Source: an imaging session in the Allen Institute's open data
# A motor cortex neuron that was rewarded but grew no more active, in a circuit busy with licking

One neuron in a mouse's motor cortex was wired to a water port. The more it fired, the faster the port approached the mouth. The mouse collected water on 101 of 134 trials, which looks like control of a single cell. But the neuron did not become more active, and its activity would have earned about as much water had it been shifted in time. The port crept forward on background fluorescence and noise, and half the rewards came without a large burst.

That creep made a useful experiment by accident. The mouse often began licking just before the port arrived, so licking started up to 1.5 s ahead of the water, and sometimes no water came. This pulls apart events that normally coincide. Most cells peaked at the first lick, with or without water. The rewarded neuron rarely burst just after that moment and often did so about two seconds later. One neighbour was active while the mouse licked in vain and fell quiet when the water came.

## The circuit and the experiment

Layer 2/3 of motor cortex combines sensory and other cortical input and passes its activity to the deeper layers that command movement. Its neurons can be trained individually. In published work on this task, mice raised the activity of a chosen "conditioned" neuron within tens of trials while most neighbours changed little (Daie and colleagues, 2026, preprint).

Here, two-photon calcium imaging followed 36 hand-picked cells in the primary motor cortex of a 14-week-old, water-restricted male. They lay 150 µm deep, presumably in upper layer 2/3, in a field 1 mm wide. The mouse carried a Cas9 transgene, but the records name no gene edit, indicator or cell type, and do not say how much training it had received. Imaging covered 103 s before the task, with no record of behaviour, and 26 minutes of the task.

A tone began each trial. The conditioned neuron then had 10 s to bring the port 7 mm forward, and a lick after arrival released water. A 3 s pause followed every trial, and after a reward it was extended until the neuron was quiet. The gain from fluorescence to port speed was cut by 46% after trial 13 and by a further 17% after trial 80.

Activity is given as ΔF/F, the fractional rise of fluorescence above baseline. A "burst" is a peak above 0.75 in the conditioned neuron, and "the neighbours" means the average of the other 35 cells. Every cell's signal includes some light from the surrounding mesh of axons and dendrites, the neuropil. All measurements come from this one session.

## 1. Background activity and noise carried the port much of the way

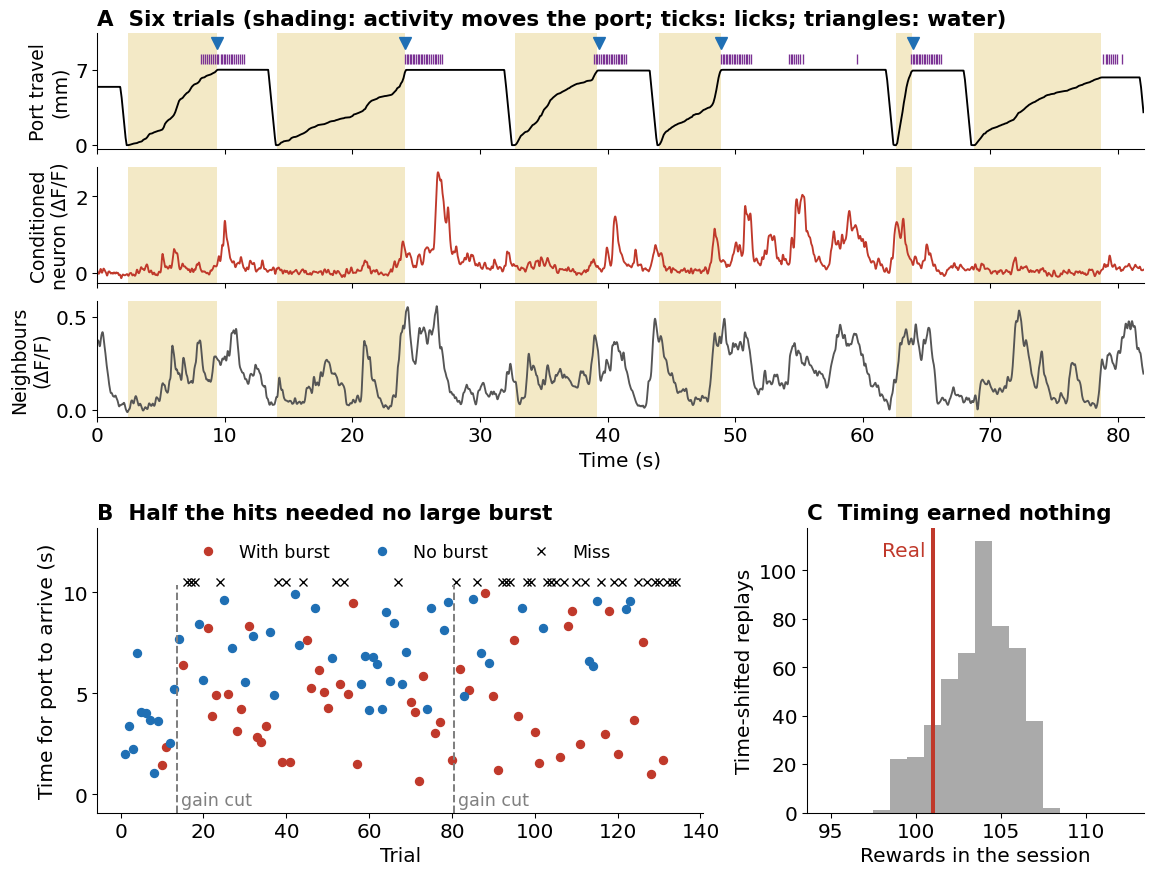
The conditioned neuron fired 168 bursts, with a median height of 1.3, and each fell to half in about 0.3 s. Bursts did matter: 51 of the 52 trials that contained one were rewarded, with a median travel time of 4.1 s. Yet 50 other trials succeeded without one, in a median of 6.8 s (panels A and B). Even when smaller events down to 0.5 are counted, 26 hits had none.

The threshold for moving the port lay at the cell's resting brightness. Upward fluctuations pushed the port forward, and downward ones could not pull it back. Between the cell's calcium transients the port crept at 1.6, 0.8 and 0.6 mm/s under the three successive gains. Meeting the deadline takes 0.7 mm/s. Success fell accordingly, from 100% to 85% to 57%. On rewarded trials roughly half the travel occurred between transients.

Measurement noise alone would produce nearly half of this creep, but activity also contributed. Between transients, the cell's fluorescence tracked its neighbours (correlation 0.57). It drove the port twice as fast in their most active quarter of the time as in their quietest. Neuropil light is the likely carrier, perhaps with isolated spikes too small to resolve. An interface meant to listen to one neuron was therefore also paying for general activity in the patch of cortex around it.

## 2. The conditioned neuron gained neither rate nor useful timing

While it controlled the port, the neuron burst 4.2, 3.8 and 3.4 times per minute under the three gains, though the first figure rests on only three bursts. It did not compensate as the task got harder. Before the task, with nothing to earn, it had burst about 12 times per minute, and it did so again in the pauses after rewards.

Only 32% of its bursts fell in the periods when they could move the port, although those periods filled 57% of the session. This looks like suppression during the trial, but the task's own rules are enough to explain it. Bursts come in clusters. The first of a cluster tends to finish the trial, and the rest fall in the pause. When the neuron's trace was shifted in time and replayed through those rules, 30% of its bursts fell inside trials. Such replays earned a median of 104 rewards (95% range 99–107), against the real 101 (panel C).

Two observations lean towards learning. Success rose from 79% to 91% between the halves of the middle gain period. The neuron's activity just before licking also grew more from the first gain period to the last than that of all but one other cell. Neither trend was reliable (p = 0.30 and 0.25), and a lower gain by itself makes it likelier that a successful trial ends in a burst.

Daie and colleagues found that conditioned neurons roughly doubled their response by trial 40, on average. A plausible reason for the difference is weak credit: water that arrives with or without a burst says little about which neuron earned it. Eleven of the first 13 rewards here came without one. A single session cannot test that explanation.

## 3. The local network rises before the tongue touches the port

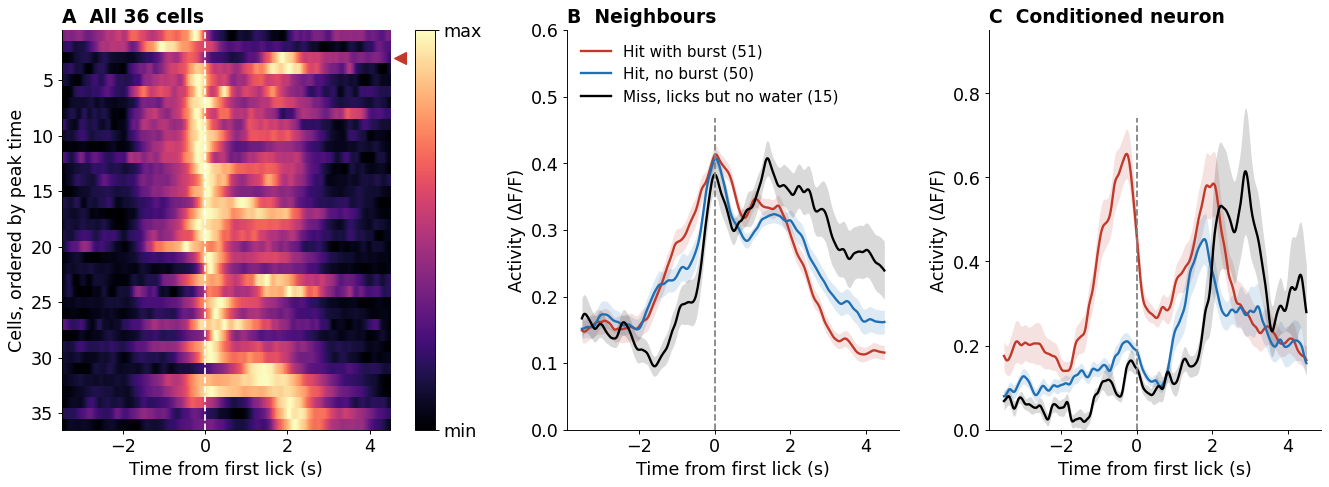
The strongest event in this circuit was the approach to the first lick. Panel A shows each cell's average, ordered by peak time on separate trials; the arrowhead marks the conditioned neuron. Of the 36 cells, 35 were significantly more active in the last half second before contact than three seconds earlier (about 25 after a rough allowance for neuropil), and 27 peaked within half a second of contact.

The neighbours climbed from 0.14 to 0.41. On average the climb began about 1.7 s before contact, was half complete at 0.55 s before, and peaked at contact itself. Single trials varied widely: in the middle half of them, the final rise above 0.25 led the lick by anything from 0.3 to 1.1 s. The long leads are partly made by the interface, because a surge of activity pulls the port in. The climb was half complete 1.0 s before contact on hits with a burst, but only 0.3–0.4 s before on other trials. The start of the trial was a much weaker event. It excited 17 cells briefly and lifted the neighbours by only 0.04.

The peak was almost identical whether the port had been driven in by a burst, had crept in, or had stopped just short on one of 15 missed trials where the mouse licked anyway (panel B). When water was delayed by more than 0.6 s, the peak stayed with the first lick, and the water added no immediate step in average activity. So the rise needs neither a burst in the conditioned neuron nor a reward.

It probably reflects the mouse sensing the port and getting ready to reach it. The first lick typically came with only 0.5 mm of travel left. Before any burst or lick, the neighbours averaged 0.10 over the first 2 mm and 0.26 over the last 1.5 mm. Distance and elapsed time grow together, however, and network activity itself moves the port. Only tongue contacts were measured, so whisking, postural shifts or licks that fell short could all contribute.

## 4. The conditioned neuron sits out the first second of licking, then bursts

Averaged over rewarded trials, the conditioned neuron appears to anticipate the lick. That is largely a product of the interface: a burst brings the port, and the port brings the lick. When the port crept in, the cell showed only a small rise before contact (panel C above). Its later activity cannot be explained this way.

From 0.2 to 1 s after a trial's first lick, the neuron produced just 5 bursts in 116 licking bouts. That is about its ordinary rate within trials, but its usual relation to its highly active neighbours predicts about 22. From 1.2 to 3.2 s it produced 62, where about 42 were predicted. Its burst rate thus rose fivefold, from 3 to 16 per minute. On rewarded trials, more than four in five of these late bursts came while the mouse was still licking.

Fatigue from an earlier burst is unlikely to be the whole reason for the lull, because a weaker version appeared on trials without one. Nor were the late bursts simply the tail of a cluster. They followed 38% of hits that had no earlier burst, against about 27% in time-shifted replays. They needed neither water nor ongoing licking. They followed 7 of the 15 misses with licking, and in six of these the tongue had already stopped touching the port. None followed the 18 misses without licking (p = 0.002), when the neighbours were also much quieter (0.14 against 0.37).

The cell therefore seems to skip the network's peak at the first lick and to join the activity that follows. Licking as such does not silence it: it burst in the first second of 9 of the 26 extra bouts that came after a reward, in pauses that its own activity tended to prolong. One guess is that it accompanies a body movement that the mouse suspends while first reaching with its tongue. Another is that neurons active during that reach inhibit it through local interneurons. Either way, the late bursts could not move the port. They also cost little, since most fell within the fixed pause: the next trial began a median of 4.8 s after water when one occurred and 4.1 s otherwise.

## 5. One cell is active during dry licking and stops when water comes

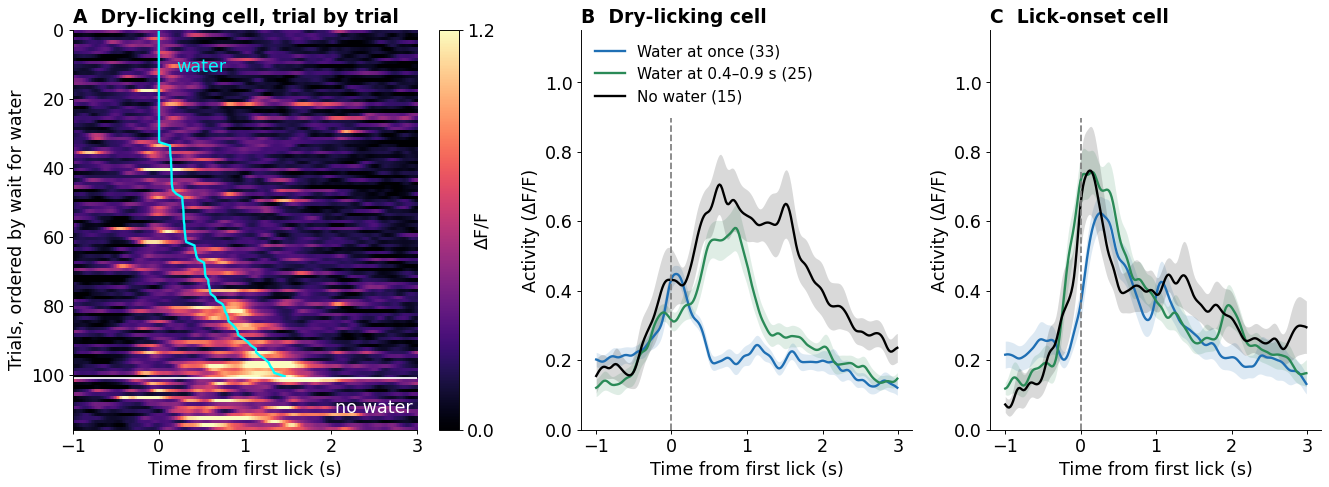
On 68 of the 101 rewarded trials the mouse licked at least once before water was available. One cell filled that gap. Its activity built up through the dry licks and collapsed after delivery, so its bright band in panel A follows the water.

On the 34 trials with more than half a second of dry licking, this cell reached 0.72 at delivery. It began to fall about 0.2 s later and was down to 0.23 by 0.65 s. It fell on all 34 trials. Meanwhile licking continued at about seven per second and the neighbours' average did not drop. When no water came, the cell stayed high, at 0.62 about 1.4 s into the bout, compared with 0.28 when water had already arrived (panel B).

Its response grew with the length of the wait (rank correlation 0.63). It ranked first among the 36 cells for this relation in both halves of the session, and the relation survived removal of the shared signal. Other cells kept different clocks. One peaked 0.1–0.3 s after the first lick regardless of when water came (panel C). Another peaked about 0.8 s after water, though it was also active in unrewarded bouts.

Dry licking alone was not sufficient. In the 26 extra bouts at the parked port, the dry-licking cell barely responded. It might signal water that is expected but has not yet come. Motor cortex is known to contain neurons that distinguish success from failure, for instance in rats grasping (Viaro and colleagues, 2025). A motor account is just as plausible. Long waits began with a more distant port (rank correlation 0.83), and tongue contacts shortened from about 70 to 40 ms once water came, which suggests a change of stroke. The cell's activity did not scale with the remaining distance across dry bouts, but those distances spanned only about a millimetre.

## 6. Most of the circuit's shared structure was there before the task

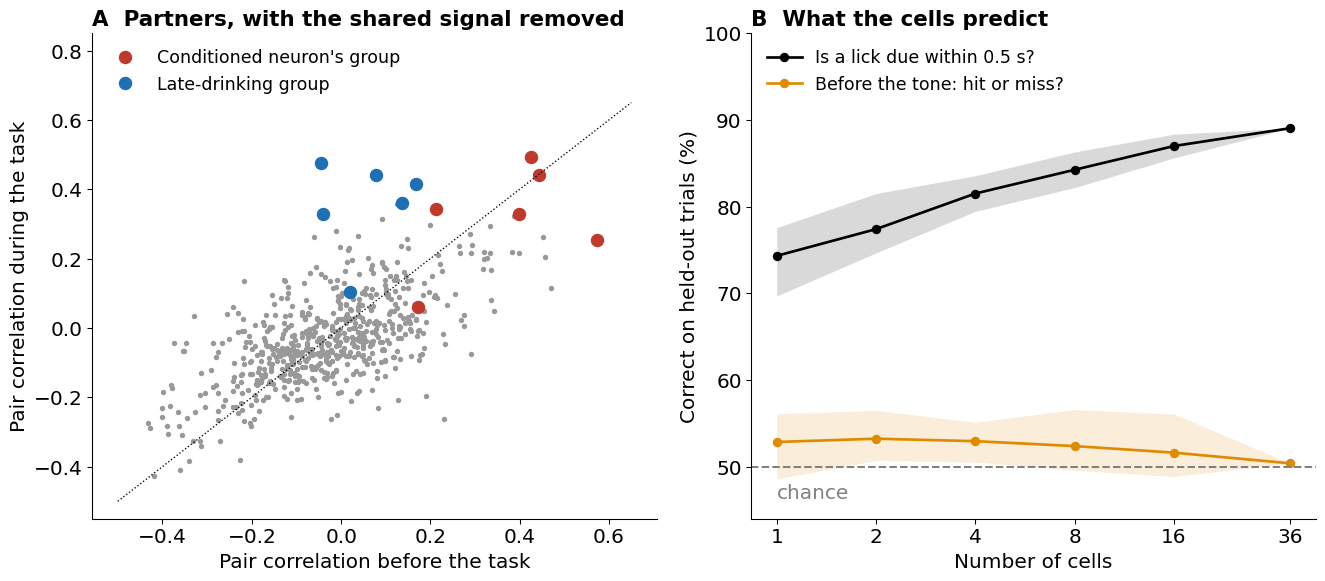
The cells rose and fell together. One shared fluctuation accounted for 45% of their variance during the task and 47% before it; unrelated traces would give about 5%. Large surges came about six times per minute in both periods and reached the same height. A quarter of the surges during the task had no lick nearby. Task events and licks together predicted only 38% of the variance in average activity.

The conditioned neuron rode these surges. Three quarters of its bursts came in the third of the time when the neighbours were most active. Before its isolated bursts within trials, they had already climbed from 0.15 to 0.26. The neuron thus joins a network event that is under way.

Brain displacement, sampled about once a second, explained only about 5% of a typical cell's variance and under 1% of the conditioned neuron's. Neuropil is a more serious rival. Its fluctuations are much more coherent than those of cell bodies (Lee and colleagues, 2017, in visual cortex), so it must inflate both the shared fraction and the count of cells rising before the lick. Bouts of movement or arousal are the likely source of the surges, as movement-related activity is widespread in the mouse brain (Wang and colleagues, 2025).

With the shared fluctuation removed, particular cells still had particular partners, and largely the same ones before and during the task (correlation across pairs 0.63; panel A). The conditioned neuron belonged loosely to a group of four whose remaining correlations averaged 0.37 before and 0.32 during. Its own three links during the task ranged from 0.06 to 0.44, and the strongest was with a cell that may share a little light with it.

Another group of four, singled out for its behaviour in the task, was the exception. Three of its members peaked late in drinking, about two seconds after the first lick. Their correlations averaged 0.05 before the task and 0.35 during it, and every task segment of matching length exceeded the earlier value. The link was strongest around licking (0.40) but persisted away from it (0.24), so drinking alone does not explain it. It was already present in the task's first two minutes. A common input engaged by the task is a plausible cause, and no change in synapses is required.

## 7. A few cells announce the lick, but none foretells success well

Because the rise before licking is so widely shared, it takes few cells to read it (panel B above). On held-out trials, a typical single cell distinguished the last half second before contact from a moment 2.5 s earlier with 74% accuracy. Four cells gave 82%, eight gave 84% and all 36 gave 89%. The warning was short: half a second earlier, all 36 managed only 68%. The plain average of the cells gave 79%, so one shared signal carries most of the warning and differences between cells supply the rest.

In the second before the tone, the same 36 cells predicted hit or miss with only 50–60% accuracy, where chance is 50% with both outcomes weighted equally. A more active network at that moment did go with somewhat faster arrival (rank correlation −0.26), probably because activity carried over into the trial. But these few cells gave no clear sign of a preparatory state that set up success.

## What this session suggests

This patch of layer 2/3 produced recurring surges with or without a task, and one of them typically accompanied the reach of the tongue. Within that common activity, individual cells marked the first lick, the wait for water and a period about two seconds after licking began. Those differences in timing are hard to attribute to background light, since cells in the same field moved in opposite directions at the same moment.

The conditioned neuron already had partners and a place in these surges, and 101 rewards did not measurably increase its output. The interface drew enough from ongoing activity and noise to keep the mouse supplied with water. Whether a threshold set above the background would have made this neuron learn remains a guess.

